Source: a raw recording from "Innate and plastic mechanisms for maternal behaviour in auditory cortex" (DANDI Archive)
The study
Isolated mouse pups emit ultrasonic distress calls, and virgin females can come to retrieve pups while co-housed with a mother and litter. The authors imaged calcium in excitatory or inhibitory auditory cortex neurons of female mice during pure tones, recorded pup calls, and calls morphed to be faster or slower. They ask how much cortical sensitivity to pup calls is innate, and how pup experience and oxytocin shape it.

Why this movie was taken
It is one of many recordings, not chosen for its content. NV37 (C57BL/6) is a pup-naive virgin female at baseline, before co-housing; her series was planned for baseline, first retrieval and 24 h later. Pure tones in half-octave steps were played, but sound times are not stored. The single grey panel shows in vivo two-photon imaging of a calcium indicator (type not recorded) in excitatory neurons; a cell brightens as calcium rises with firing. Imaging was at about 3.9 frames per second; the 59.14 s clip (232 frames) comes from raw frames 28-261 of 1450. It has a 3-frame (0.8 s) running mean, light smoothing, fixed contrast and 1.5-fold enlargement. Neither motion nor bleaching was corrected. Scale and orientation are not recorded.

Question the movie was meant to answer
Do any excitatory neurons change in brightness during the tone session, which ones, when and for how long?

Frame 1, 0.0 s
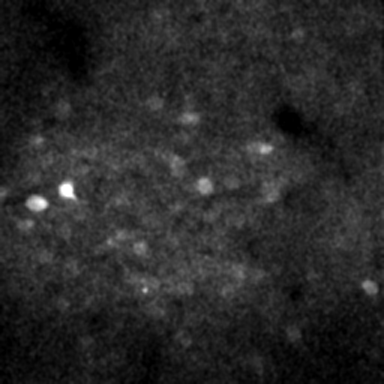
This is a sheet of auditory cortex in a living, pup-naive virgin female, where excitatory neurons receive thalamic and local cortical input and spike when sound drives them strongly enough. Each spike opens voltage-gated calcium channels, and the indicator in the soma brightens, then fades over hundreds of milliseconds to seconds as calcium is pumped out and unbinds. In mouse auditory cortex generally, a given tone drives only a sparse and variable subset of excitatory cells, because their tuning differs and inhibition is strong. The tones here probe that baseline tuning before any pup experience, though without sound times no brightening can be tied to a particular tone.

At this moment most labelled neurons are probably near resting calcium: a scatter of dim somata barely rises above a hazy neuropil of out-of-focus dendrites and axons. Two neighbouring somata are far brighter, one tapering into a short process that is probably a proximal dendrite. They may be firing, but heavy indicator expression or chronically raised calcium in an unhealthy cell would look the same; only a later rise or fall can decide. A few moderately bright cells lie scattered elsewhere. The dark, unlabelled patch and the band running from it are probably blood vessels, which absorb light and carry no indicator.

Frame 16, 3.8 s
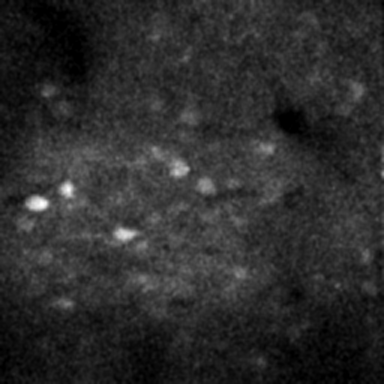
A small, scattered group of excitatory neurons raises calcium almost together between 3.1 and 3.8 s. A spindle-shaped soma in the central-left neuropil goes from barely visible to one of the brightest cells, a rounder soma nearer the centre brightens clearly, and several others rise weakly far across the sheet. Near-synchronous onset in separated cells suggests shared input, probably a tone, though a spontaneous network event would look alike. A focus shift is unlikely, since the steady round soma and the vessel keep their appearance. Most labelled cells do not join, so recruitment is sparse.

The tapering soma instead fades throughout the interval, and its process drops out of view. That favours calcium clearing after firing before the clip began, perhaps with waning spikes, over fixed heavy expression. The soma near the opposite edge also dims. The tapering cell's bright neighbour barely changes, so its high signal remains unexplained.

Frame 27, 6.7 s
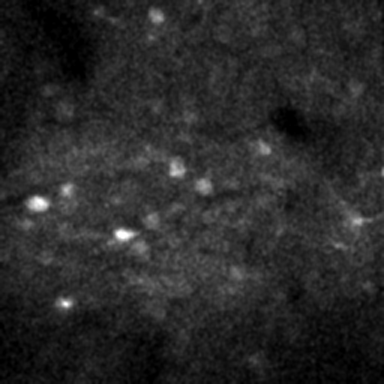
Excitatory neurons are now recruited in turn rather than as one group. The spindle-shaped soma completes the rise it began at 3.3 s, reaching a plateau by 4.4 s that lasts through most of the interval, and a thin process on its flank is brightest with it until about 5.1 s. Calcium in both compartments suggests a burst, probably with spikes backpropagating into a dendrite. The process then fades while the soma stays high, as expected if thin branches clear calcium faster, though continued firing could also hold the soma up.

Two distant cells, one at lower left and one near the upper edge, rise at about 4.4 and 4.6 s and remain bright past 6 s, so shared input is again plausible. A small soma beside the spindle cell emerges from about 5.6 s, and by 6.1 s a neuron at the far edge lights up with its processes, about 2 s after the first group. These later onsets may reflect another tone, spread through local connections or independent spontaneous firing. Meanwhile the rounder soma, which lies beside the steady round central one, peaks near 4.6 s and declines with the tapering cell, whose bright neighbour still holds steady.

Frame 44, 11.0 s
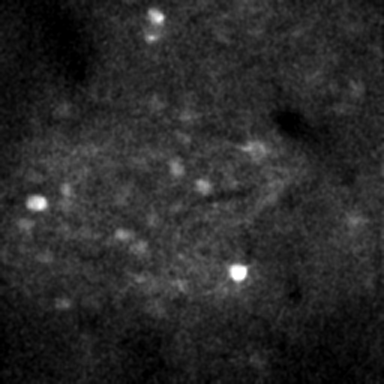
Activity passes to a different set of excitatory neurons while the earlier responders clear their calcium. A soma in the lower neuropil stays barely visible through 9.5 s, shows a ring of signal by 10.2 s, and is the brightest cell by 11.0 s. A rise that keeps growing suggests a strong or repeated burst; the ring fits indicator kept out of the nucleus, as in healthy cells. A small structure beside the upper-edge neuron also brightens by 10.2 s, so shared input is possible. The cell near the vessel gains a bright process by 11.0 s, though its outline also changes, so a slight focus shift may contribute.

The spindle-shaped soma declines from about 7.4 s over more than 3 s, suggesting waning spikes or slow calcium clearance. The lower-left cell and the distant neuron with its processes fade too. The upper-edge soma climbs further and stays high, probably through continued firing. The tapering cell's neighbour remains bright throughout.

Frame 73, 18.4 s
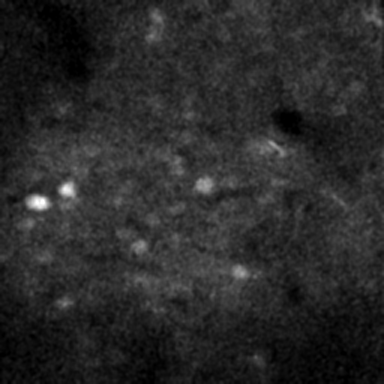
The tapering neuron fires again, which settles the first question about it: this cell is responsive, not fixed in brightness. Its calcium jumps between 13.6 and 14.8 s, filling the soma and its short process together, as expected if a burst backpropagates into a proximal dendrite. Both then dim, with the process nearly gone by 18.4 s and the soma still raised. Its bright neighbour stays high without joining, so the burst is not shared even between adjacent cells. A tone matching this cell's tuning or a spontaneous burst could cause it.

Just before this, the round central soma has a transient of its own: it rises at about 12.5 s, peaks near 13.1 s and loses much of the rise by 15.4 s while the plane holds still, so firing is the likely cause. The lower neuropil soma loses calcium gradually from 11.3 to 18.4 s, probably through slow clearance with dwindling spikes. The spindle cell fades too. The larger upper-edge soma keeps fading, but its small companion brightens again near 16.4 s. The lower-left cell rises again from about 15 s and has lost about half of this by 18.2 s.

By 18.4 s two aligned thin segments appear beside and beyond the vessel, probably one neurite crossing the plane, and a structure brightens at the upper corner. Calcium entry is plausible, but a slight focus shift could also reveal the neurite.

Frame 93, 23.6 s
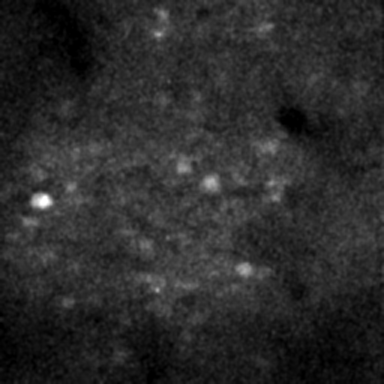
Excitatory activity continues to move between scattered cells, with brief, staggered transients rather than a shared event. A lower-field soma appears by 19.2 s, peaks near 19.7 s and falls to half by 21.5 s. The soma beside the steady round central cell, a member of the first shared event, fills in as a ring by 21.0 s and loses half of its rise by 22.5 s, a smaller and shorter response than before. An elongated structure near the upper edge emerges at 21.0 s, peaks at 21.8 s and has largely faded by 23.6 s, consistent with a short burst. These different onsets could reflect successive tones or independent spontaneous firing.

The neurite segments by the vessel disappear by about 20–21 s while the vessel holds its place, which makes calcium entry more likely than a focus shift. The tapering neuron keeps clearing calcium and is nearly back to baseline, while its neighbour stays bright.

From about 23 s the vessel and somata begin to shift together, so the tapering cell's last drop and the bright spots below the vessel and in the lower neuropil may partly reflect tissue motion. The spots below the vessel lie where a faint ringed soma showed at 8.5–9.5 s, so they may be that cell.

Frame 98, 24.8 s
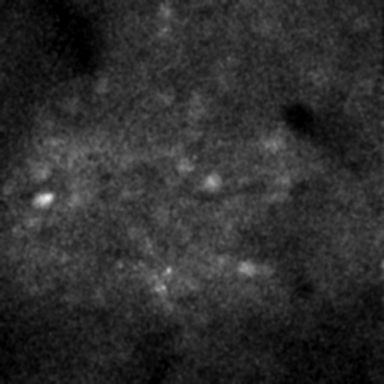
The imaged plane is moving through the tissue, so most of the brightness changes here probably do not report firing. Both vessels shift and change profile, while several somata, including the upper-edge pair, shift and dim together. The tapering cell's bright neighbour turns from a round profile into a dimmer, oblique one between 24.3 and 24.8 s, as expected if the plane now cuts a different level of the same soma. Its first clear dimming therefore says little about its calcium. Animal movement or brain displacement inside the skull could cause this.

In the lower neuropil, a tiny punctum brightens sharply by 23.8 s, holds until about 24.3 s, then fades as a loose cluster of puncta emerges around it by 24.8 s. Neurites or other small bright bodies entering and leaving focus are the likelier source, although local calcium entry in a dendrite cannot be excluded. The spots below the vessel blur and fade too, which strengthens the earlier suspicion that motion revealed them.

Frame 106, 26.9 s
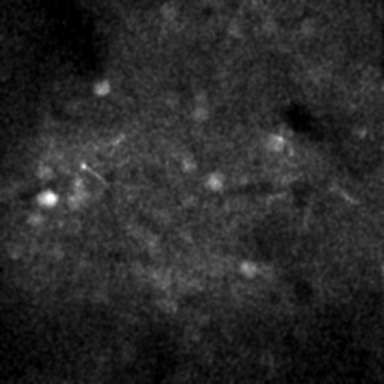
The cortex does not return to its earlier plane but goes on sliding and settles at a new level, so different excitatory neurons are now in view. The vessels and somata end up displaced by more than half a soma's width. The tapering cell's bright neighbour regains its full, round profile by 25.6 s, so it spans both levels and its dimming was a change of optical section. The lower-neuropil puncta begin to disperse. The soma beside the large vessel and a punctum with a thin tail, probably a dendrite turning through the plane, emerge by 25.6 s during the slide. Motion may have revealed them, although calcium entry could add to the signal.

From about 26.4 s a soma brightens just beside where the tapering neuron lay, with a process running across that neuron's place. Its centre is close to a soma's width from the tapering soma's when both are placed against the steady neighbour. It is therefore probably another neuron, or else a different level of the same one, and its rise cannot be counted as a burst of the tapering cell. The neighbour stays steady, so calcium entry is plausible. The cell near the smaller vessel brightens by 26.9 s, and a thin neurite beyond that vessel, in line with the segment seen at 18.4 s, appears by 26.6 s. Continuing motion leaves both uncertain.

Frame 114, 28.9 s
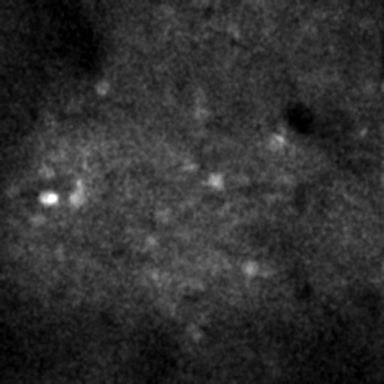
The soma adjoining the tapering neuron's place extends its calcium rise. It and its process brighten strongly from 27.1 s and stay high through 28.9 s, with fine branches faintly visible above them around 27.6–28.2 s. The steady neighbour remains bright, so a general gain in signal cannot explain this, and spikes with calcium entering a proximal dendrite are a likely cause. The plane is still settling at its new level, though, as the smaller vessel becomes rounder over the same interval, so better centring could add to the rise. Whether this is a second neuron or another level of the tapering one remains open. The cell by the smaller vessel also sharpens around 27.6–27.9 s before fading, and a weak soma appears low in the field by 27.6 s. Shared input is possible.

The nearby punctum and tail fade while the adjoining soma is still bright, so they do not simply follow its calcium. The neurite beyond the smaller vessel weakens too, and these thin structures may be leaving focus. The soma beside the large vessel dims gradually, losing less than half of its rise by 28.9 s, a pace that fits calcium clearance, though the same shift could contribute.

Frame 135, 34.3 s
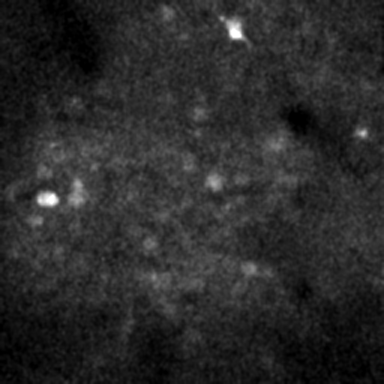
An excitatory neuron near the upper edge starts a strong, sustained response. It is barely visible at 29.7 s, then by 30.7 s its soma and two opposed processes, probably proximal dendrites, stand out together. The tissue holds its new level at this onset, so firing is the likely cause. Its soma grows brighter through 34.3 s, suggesting repeated spikes add calcium faster than it clears. The processes weaken by 33.3 s and return at 34.3 s, consistent with renewed firing, although slight focus changes could alter such thin branches.

The soma adjoining the tapering neuron's place dims to about half by 30 s and brightens again at 31.7–32.3 s, with fine branches above it, while another upper-edge cell and a nearby neurite light up too. These coincident rises could come from shared input, but the tissue jerks slightly then and even the steady neighbour dims for a moment, so motion may expose some of the fine structures. The neurite fades quickly and the second upper-edge cell falls to half by 33.3 s, while the adjoining soma stays partly raised.

A small cell or neurite beyond the smaller vessel brightens briefly at 30.2 s and more strongly at 34.3 s. The soma beside the large vessel fades away, and the tapering cell's neighbour otherwise stays bright.

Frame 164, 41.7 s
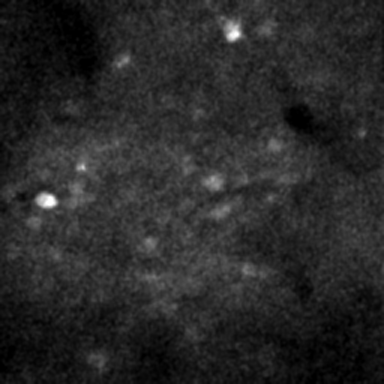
A previously quiet excitatory neuron fires a strong burst. It lies next to the round central soma but on the opposite flank from the cell of the first shared event, so it is a different neuron. It is faint at 36.9 s, and by 37.6–37.9 s its soma and a tapering process, probably a proximal dendrite, are among the brightest structures in the field. Both dim to about half by 39.2 s and only a faint soma remains by 40.5 s, the fast rise and slower clearance expected when spikes end.

The upper-edge neuron's signal falls by 36.4 s, recovers by 37.6 s, declines from 39 s and jumps at 41.2–41.5 s. The tissue jerks near 36.5 and 40.5 s and the steady neighbour dims both times, so the first dip may be motion; the last jump far exceeds the level before the second jerk, so renewed firing is likely there. A lower-field soma with a ring of signal appears at 37.4–37.9 s and again at 41.5 s, which hints at shared input, though motion has not been excluded. An elongated structure beside the upper-edge neuron, at the site that flashed at 21.8 s, brightens again at 38.2–38.7 s.

The soma adjoining the tapering neuron's place loses signal by 41.7 s. A body beside the large vessel, not the soma seen there at 26 s, and a punctum near the tapering cell's place emerge around 40.5 s, when motion could reveal them.

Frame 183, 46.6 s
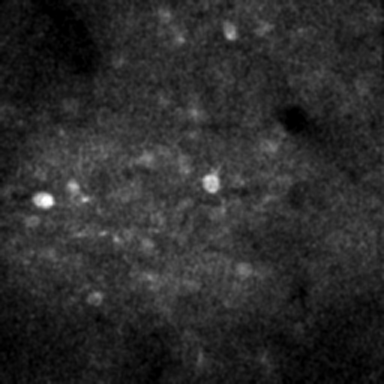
The round central soma shows its clearest rise since its transient at 13 s: it changes little through 45.8 s, then by 46.6 s becomes a bright ring with a thin process above it. A burst filling the cytoplasm around an indicator-poor nucleus would do this, with calcium also entering a proximal dendrite. However, a small ringed soma in the lower neuropil and a row of puncta, probably one neurite skimming the plane, emerge at the same time. The tissue, displaced since about 25 s, has been sliding back toward its earlier position, fastest from about 44.5 s, and the small vessel changes profile, so a new focal level probably contributes. Shared input is therefore only one possibility.

Before this, activity appeared to wind down. The upper-edge neuron dims gradually over the interval, as if its spiking has waned, though it may also be leaving the section. The lower-field soma that had paired with it fades faster, to near baseline by about 44 s. From 45.1 s the tapering neuron's own place lights up again while the adjoining soma disappears, as expected if the section is returning to the level where the tapering cell lies. A punctum joins it at 45.8 s.

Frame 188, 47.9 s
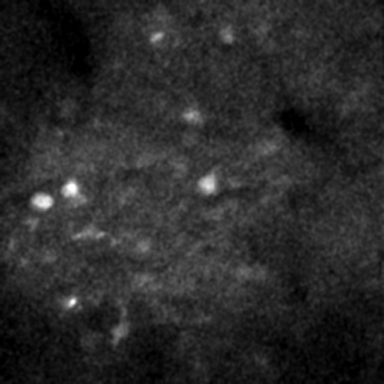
The cortex is still sliding back toward its earlier plane, so much of this turnover is probably structure coming back into section, with firing perhaps added. The smaller vessel goes from a round to a slanted profile by 47.6–47.9 s. Over the same interval the lower-neuropil ringed soma fades and a compact bright body appears from 47.1 s where the lower-left cell lay early in the clip, so that cell is probably returning to view. A soma with a thin process, probably a dendrite, appears low in the field from 47.4 s. The row of puncta joins into a segment with a triangular bulge, supporting one neurite or the edge of a cell body with its dendrites. It follows the line of the process that brightened beside the spindle cell at 4.4 s, while that soma stays dim.

The round central neuron keeps brightening until 47.1 s, then loses about half of its rise and its ring by 47.9 s. Its transient at 13 s faded about as steeply with the plane at rest, so a burst remains possible, but a section leaving the nucleus would look similar.

The tapering neuron is the best candidate for firing: it was already in section by 46.6 s, and its soma brightens strongly from 47.4 to 47.9 s while its neighbour stays bright. Its adjoining punctum blurs, however, so better centring of the soma could also contribute.

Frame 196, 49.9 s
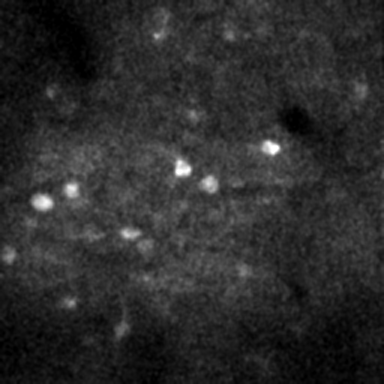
Separated excitatory neurons raise calcium almost together between 49.2 and 49.9 s, and much of the group that fired at 3.3–4.1 s takes part again. The cell beside the round central soma goes from a faint outline to a bright triangular soma with a thin process, probably a dendrite. It and the spindle cell both fired in the first event, as did two weaker somata, one by the large vessel and one at the opposite edge, which also brighten now. The cell that burst at 37.9 s is another neuron and stays dark. The neuron near the smaller vessel rises slightly ahead and had no clear part in the first event, and a soma at the near edge also joins, so membership overlaps but is not identical. The running mean blurs any finer order. The plane is close to its early level and the main cells were already faintly in section, so firing explains this better than motion. The recurrence points to shared input or connections within the group; a repeated tone or a spontaneous network burst could drive it.

Before that, the plane settles as the vessel becomes rounder by 48.6 s and the round central neuron regains its ring, supporting some effect of section. This neuron does not join the event, and the tapering cell dims beside its steady neighbour, so recruitment remains selective.

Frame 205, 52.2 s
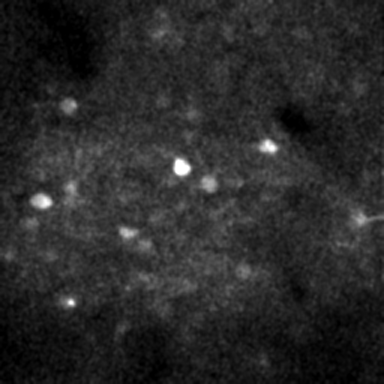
The neuron beside the round central soma turns the shared event into its own prolonged response. Its calcium climbs further by 50.2 s, fills the whole soma by 50.7 s and stays high through 51.7 s, with a second thin process, probably another dendrite, on its lower flank from 50.7 s. The signal is clipped over most of the soma, so its true peak is hidden. Repeated spikes probably outpace clearance; by 52.2 s the process is nearly lost and the soma is slightly smaller. Its partners, the smaller-vessel cell and the spindle cell, hold and then dim modestly, so the same apparent input yields different responses. The tapering neuron keeps fading beside its steady neighbour.

The far-edge neuron and its process, which lit up about 2 s after the first shared event, follow this one too, emerging from 50.7 s and strengthening to 52.2 s. The lower-left cell also climbs again at about 51.2 s, as it had soon after the first event. This repeated late recruitment suggests activity passing to the same followers, though two examples could still be chance. A soma near the large vessel, distinct from those seen there earlier, rises from 51.2 to 52.2 s. The low soma with its process fades over the same period, so a slight focus change probably contributes to some of these changes.

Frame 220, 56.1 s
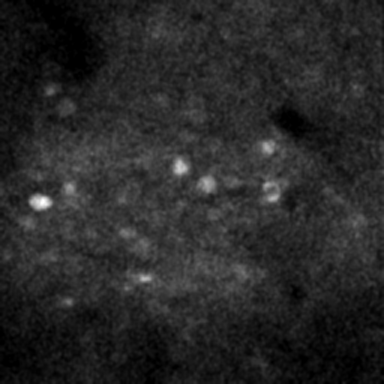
The shared event is now decaying, and a new set of excitatory neurons takes over. The neuron beside the round central soma stays high at 52.7 s, then loses calcium steadily, reaching about half by 55.8 s, and is still raised at 56.1 s. Its response in the first shared event had fallen to half within about 2 s of its peak, so this one is much longer, as expected if more calcium must be cleared or some spikes continue. Its partners clear sooner: the smaller-vessel cell falls to half by about 53.3 s, and the spindle cell is nearly gone by 54.3 s. The far-edge neuron and the lower-left cell fade too, and with the plane nearly still calcium clearance is the likeliest cause. The round central soma and the tapering cell's neighbour barely change, so a general loss of signal is unlikely.

A neuron below the smaller vessel, seen only as a faint ring at 8.5–9.5 s, becomes a clear ring at 54.8 s, peaks around 55.3 s and keeps about three quarters of its rise at 56.1 s, probably a burst in a healthy cell with an indicator-poor nucleus. The small body by the large vessel that took part in both shared events rises with it, and a lower-neuropil one follows by 55.3 s, so shared input is possible.

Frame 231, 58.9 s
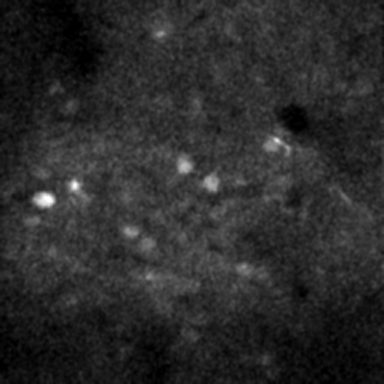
The tapering neuron fires its strongest burst of the late clip. Its calcium jumps between 56.1 and 56.6 s, saturating the soma and filling its short process, peaks around 57.1–57.3 s, and is still mostly raised at 58.1 s. Its neighbour stays bright throughout, so the burst is again this cell's own. The soma then drops abruptly by 58.4 s, just as the tissue begins to slide again, and only a compact bright core remains at 58.9 s, so motion adds to calcium clearance in that fall.

A kinked, branching process beside the smaller-vessel cell and a thin neurite beyond the vessel appear in the same half second. They lie where the aligned segments showed together at 18.4 s, so they are probably the same neurite, and their onset comes while the plane is nearly still, which favours calcium entry. Focus still affects them: the vessel becomes rounder by 57.1 s, and the process blurs and sharpens again as the vessel slants at 58.4 s and rounds at 58.9 s. The ringed neuron below keeps fading after its peak at 55.3 s, falling to half by 56.9 s, probably through calcium clearance.

Later, an upper-edge neuron emerges by 58.4 s, while the spindle cell brightens modestly. Tissue movement at that moment leaves both uncertain. The clip thus ends as it ran, with sparse, changing recruitment that cannot be assigned to particular tones.

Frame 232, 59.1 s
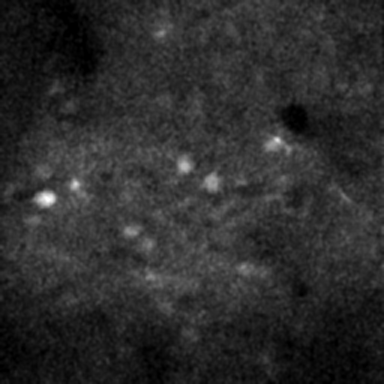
No excitatory neuron clearly starts firing in this last quarter second, and successive frames share most of their averaged data, so even small changes here carry little weight. The tapering neuron's remaining bright core dims further. Calcium being pumped out after the burst would add to this, but the tissue is sliding in the same direction as it did near 24 s, when this cell also left the section, so movement probably accounts for much of the drop. Its steady neighbour and the spindle cell shift and lose a little brightness too, and the kinked process by the smaller vessel softens. The round central soma and the cell beside it hold their levels.

Across the clip, the tapering neuron gives the best evidence for repeated firing while it is in section, since its bursts recur while its neighbour stays bright. That neighbour shows no clear transient of its own and dims only when the tissue jerks, so whether it fires steadily, expresses heavily or is unhealthy remains open.

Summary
Excitatory neurons in auditory cortex fire when thalamic and local excitation overcomes inhibition, and the indicator reports the resulting calcium rise and slower clearance. Here firing appears sparse and shifts between cells. Scattered neurons, including the spindle-shaped cell and the cell beside the round central soma, rise together at 3.3–4.1 s, and a far-edge neuron follows at 6.1 s. Others then take over, such as a lower-neuropil soma at 11.0 s. The tapering neuron bursts at 13.6–14.8 and 56.1–57.3 s, filling its process, probably a proximal dendrite, and probably at 47.4–47.9 s. The tissue slides to a new level at 23–26 s, stays displaced for about 20 s and slides back by about 48 s, so partly different cells are seen in between. There an upper-edge neuron responds from 30.5 s and again at 41.2 s, and a neuron on the other flank of the round central soma bursts at 37.6 s. After the return, at 49.2–49.9 s, much of the first group fires together again with the smaller-vessel cell, and the far-edge neuron follows at 51 s.

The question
The movie answers this partly. Yes, several excitatory neurons change brightness in ways best explained by calcium. The tapering neuron is bright at 0.0 s, fades, and bursts again at 14.8 and 56.6 s while its neighbour stays bright; the rises beside its place at 27–36 s probably belong to another cell. The lower-neuropil soma rises at 10.5 s and falls to half by 15.6 s. The upper-edge neuron brightens at 30.5 s and is visible, with dips partly due to motion, until the tissue slides back. The neuron that bursts at 37.6 s lasts about 2–3 s. The cell beside the round central soma responds at 3.8 s for about 2–3 s, weakly at 21 s, and from 49.9 s to the end. The spindle cell responds at 3.8 s for about 6 s and at 49.9 s for about 4 s. Durations include indicator decay. Thin neurites and cells appearing during the slides remain uncertain. Without sound times, no rise can be called tone-evoked.

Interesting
1. Two shared events 46 s apart recruit much of the same group. The spindle cell, the cell beside the round central soma and two weaker cells rise together each time, and the far-edge neuron follows after about 2.3 and 1.1 s. In auditory cortex repeats of one sound generally activate differing subsets of co-tuned cells (PMC12685297), so partial overlap fits a repeated tone, but a spontaneous ensemble fits too. I am fairly confident of the overlap and unsure of its cause. Motion-corrected correlations across all 1450 frames, with sound times, would test it.

2. The cell beside the round central soma falls to half within about 2 s of its peak in the first event, but takes about 6 s from onset in the second, when its signal is clipped. More spikes, persistent firing or a larger calcium load could explain this. I am confident of the difference and unsure of its cause. Targeted electrical recording with imaging would separate them.

3. The tapering cell's neighbour stays bright without a clear transient, and its brief dips match tissue jerks. It could have heavy expression, chronically high calcium or steady firing. In mouse cortex, neurons with nucleus-filling GCaMP become less responsive (PMC9699699), which would fit if this indicator is of that kind. I am confident it remains bright, but not why. A z-stack checking whether indicator fills its nucleus, repeat imaging over days and a calcium-insensitive co-label would help.

